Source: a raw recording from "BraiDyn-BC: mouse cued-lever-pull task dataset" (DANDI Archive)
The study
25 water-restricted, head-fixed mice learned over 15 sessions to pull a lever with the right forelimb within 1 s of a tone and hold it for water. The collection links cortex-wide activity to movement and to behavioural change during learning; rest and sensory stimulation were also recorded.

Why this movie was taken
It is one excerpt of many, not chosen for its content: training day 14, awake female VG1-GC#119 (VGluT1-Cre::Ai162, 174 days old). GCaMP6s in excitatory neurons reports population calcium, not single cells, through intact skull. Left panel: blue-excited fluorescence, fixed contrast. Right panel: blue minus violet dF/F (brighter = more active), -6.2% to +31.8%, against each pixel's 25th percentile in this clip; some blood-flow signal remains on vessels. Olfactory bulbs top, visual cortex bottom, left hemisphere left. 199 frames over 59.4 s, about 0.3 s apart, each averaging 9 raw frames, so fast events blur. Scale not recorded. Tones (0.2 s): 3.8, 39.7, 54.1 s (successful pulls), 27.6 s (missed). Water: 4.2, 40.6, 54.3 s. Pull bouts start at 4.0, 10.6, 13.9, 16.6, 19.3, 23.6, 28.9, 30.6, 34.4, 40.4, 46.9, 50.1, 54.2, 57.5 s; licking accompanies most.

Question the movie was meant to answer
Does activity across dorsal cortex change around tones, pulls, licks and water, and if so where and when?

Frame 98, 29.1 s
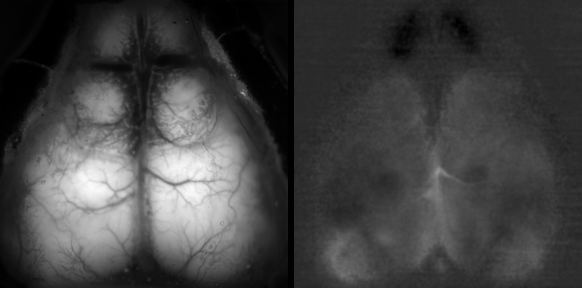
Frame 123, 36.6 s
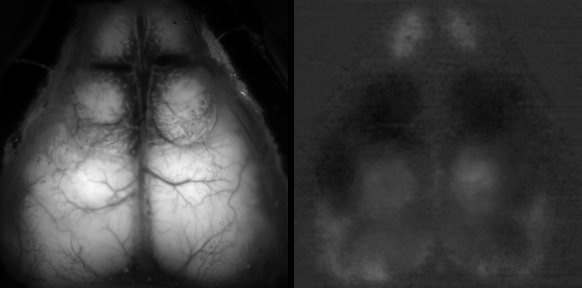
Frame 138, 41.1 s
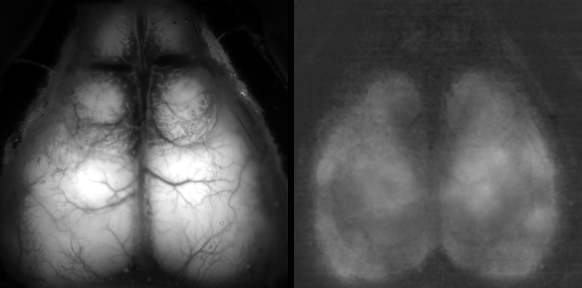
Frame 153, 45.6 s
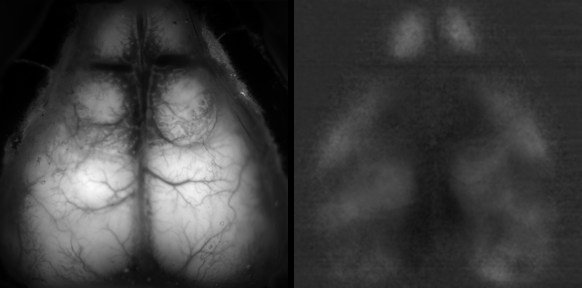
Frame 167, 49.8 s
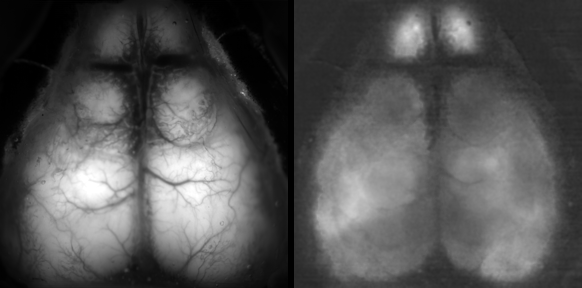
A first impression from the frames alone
A repeated two-step onset: medial posterior cortex is up first while the ovals lag, then the two swap. Seen: in the first frame after pull onset at 23.7 s (untoned), 29.1 s (late pull), 40.5 s and 54.3 s (rewarded), a fan of medial posterior cortex, wider than the sinus, is relatively raised while the paired ovals are still local lows. By 42.3 and 55.8 s the ovals are among the most active areas and medial posterior cortex is low. The notes treat the 54.3 s case as a possible tone or alerting effect. The untoned 23.7 s case, and the weak midline rise already present at 39.0 s before a tone, argue against tone specificity. Inference: when the mouse leaves deep stillness, excitatory neurons may pass through a fixed sequence, from an internally driven or alerting midline state to a limb-feedback state. The motif is absent at 57.6 s and weak at 16.8 s, so it may require a preceding deep quiet. Residual blood-volume signal beside the sinus and the percentile baseline could exaggerate it.

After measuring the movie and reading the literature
Midline cortex rarely leads; stillness explains most cases
When a still mouse starts to pull the lever, midline and limb-side cortex usually brighten in the same third of a second, and the midline looks ahead mainly because the side patches were already darker during stillness, although in a minority of pulls, mostly in other recordings, the midline really does rise first.

What could not be tested comes first: 0.3 s frames cannot resolve leads below about 0.1 s, the violet channel is not separate, and no well-sampled null matched for stillness was possible. One test went against my first reading: medial-first rises precede the oval rise in 11 of 57 onsets over six movies (shuffle 4.7, p=0.004; reverse order 4 of 47).

The first reader's picture is real: at 23.7, 29.1, 40.5 and 54.3 s, and also 34.5 s, medial posterior cortex is brighter than the paired ovals in the first frame, and the order then reverses. The proposed fixed sequence is not supported here. In 10 of 11 onsets both regions rise at least 2% in the same frame, and the ovals rise at least as much in 9 of 11, and in 4 of the 5 motif onsets, in both the corrected and the uncorrected signal for all 11. The gap is already present before all five motif onsets and shrinks on average from 4.5 to 3.1%. So the first frame is mostly the map of stillness with a broad rise added. That rise is not uniform (CV 0.22-0.50); places that were lower rise more. Afterwards medial cortex levels off early while the ovals climb for about a second. This explains why the motif needs stillness but no tone.

Over six movies the ovals step at least as much in 43 of 58 onsets, and 20 of 22 first-frame medial-above-oval cases were already so beforehand. But the generalisation is limited. In GC#119 on day 8 and in GC#125, five onsets have a medial step with little oval step and none the reverse; at 45.3 s (day 8) and at 27.0 and 46.2 s (GC#125) paired strips beside a darker sinus brighten first, which looks like cortex, not vessel. Whether these are an onset step or just a bump common in stillness is unresolved: the same bump occurs in 22 of 113 quiet windows without an onset, the same 19%, though in 0 of 10 in those two movies. Sinus flashes and each pixel's own percentile zero probably exaggerate the fan.

The dataset paper says many areas share similar pull-aligned onsets and differ in persistence. PMC10120783 reports cortex-wide onset increases with somatosensory cortex largest later, in walking. What is left as new is small: the map of stillness lingering into the first frame, and a minority of medial-first onsets. Cause and neuronal origin are inferred, not shown.

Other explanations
1. Occasional true medial lead of 0.3-0.9 s. For: medial-first in 11/57 onsets, shuffle 4.7, p=0.004, stable over three thresholds (p 0.004-0.005); reverse 4/47 at the main threshold. In GC#119 day 8 (45.3 s) and GC#125 (27.0, 46.2 s) paired parasagittal strips, darker on the sinus itself, brighten before the ovals, unlike vessel signal. Against: the shuffle is not matched for quiet state; the same bump occurs in 22 of 113 quiet windows with no onset (19%) against 11/57 before onsets (19%), though 0 of 10 windows in GC#119 day 8 plus GC#125. So it may be a feature of quiet, not an onset step. About 0.2 that it is a real onset-related lead.
2. True lead under 0.1 s at every onset. For: 20%-of-own-peak crossing about 0.06 s earlier medially, 50% about 0.19 s; raw cross-correlation 0.48 versus 0.23. Against: early plateau gives the same; fixed +2% crossing gives none; sinus shows similar asymmetry. About 0.08.
3. Vessel residual brightens the fan: sinus flashes in frames 80, 98, 182, medial-sinus r=0.85. Against: five-onset step 6.0 at the midline, 5.1 at 26-30 px. Contributor, about 0.4.
4. Percentile zero makes ovals look low (SD 6.7 versus 3.0). Steps are unaffected by an offset. Contributor, about 0.5.

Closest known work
Nearest: PMC10120783 (opened, passages): cortex-wide increases at locomotion onset that diminish in steady walk, when S1 nodes are largest. Same: global start, later S1 dominance. Differs: walking, and it does not describe the quiet-state map. Left as new: only that the low ovals of stillness stay visible for about a frame, and the minority medial-first onsets.
PMC12307678 (opened): same data; similar onsets, different persistence; one session.
PMC9671502 (opened, passages): self-initiated lever pulls preceded by multi-second widefield changes; limb S1 most informative; no medial-first order in passages read.
PMC13313688 (opened, passages): retrosplenial cortex first to discriminate context after a whisker stimulus; not movement onset.
PMC9876570 (abstract only): retrosplenial deactivation around awake ripples; different event.
PMC5723385: not in the open collection.

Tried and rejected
Tests the claim needs and could not have: full frame rate, separate violet channel, state-matched null with enough quiet windows, atlas registration.
My first shuffle found no pre-onset medial bumps above chance, but it aligned to the first global jump, which can be the medial rise itself; a check realigned to the oval rise and came out positive, so a check is withdrawn on this point.
My earlier statement that medial-first onsets are outnumbered by the opposite is withdrawn: the 8 oval-only onsets come from other mice with weaker medial signal.
Sinus regression removed the cross-correlation asymmetry but also removed or reversed known synthetic leads: uninformative.
The crossing test on medians detects a synthetic lead present at every onset (0.15 s gave 0.04-0.10 s; 0.3 s gave 0.11-0.16 s; real -0.02 to 0.01); it cannot exclude leads in a minority.
Ovals fit a 0.6 s low-pass of medial cortex slightly better (0.85) than a one-frame lag (0.81) in this movie; too coarse to decide.
Day 8, 37.2 s: medial step 11.9 against 2.4, unexplained.
Projection, averaging, excerpting: each pixel's own 25th-percentile zero can create 'above/below' but not steps; 9-frame averaging can hide leads below about 0.1 s and merge a two-step rise; one minute per session was sampled. Intact-skull scatter mixes nearby tissue.

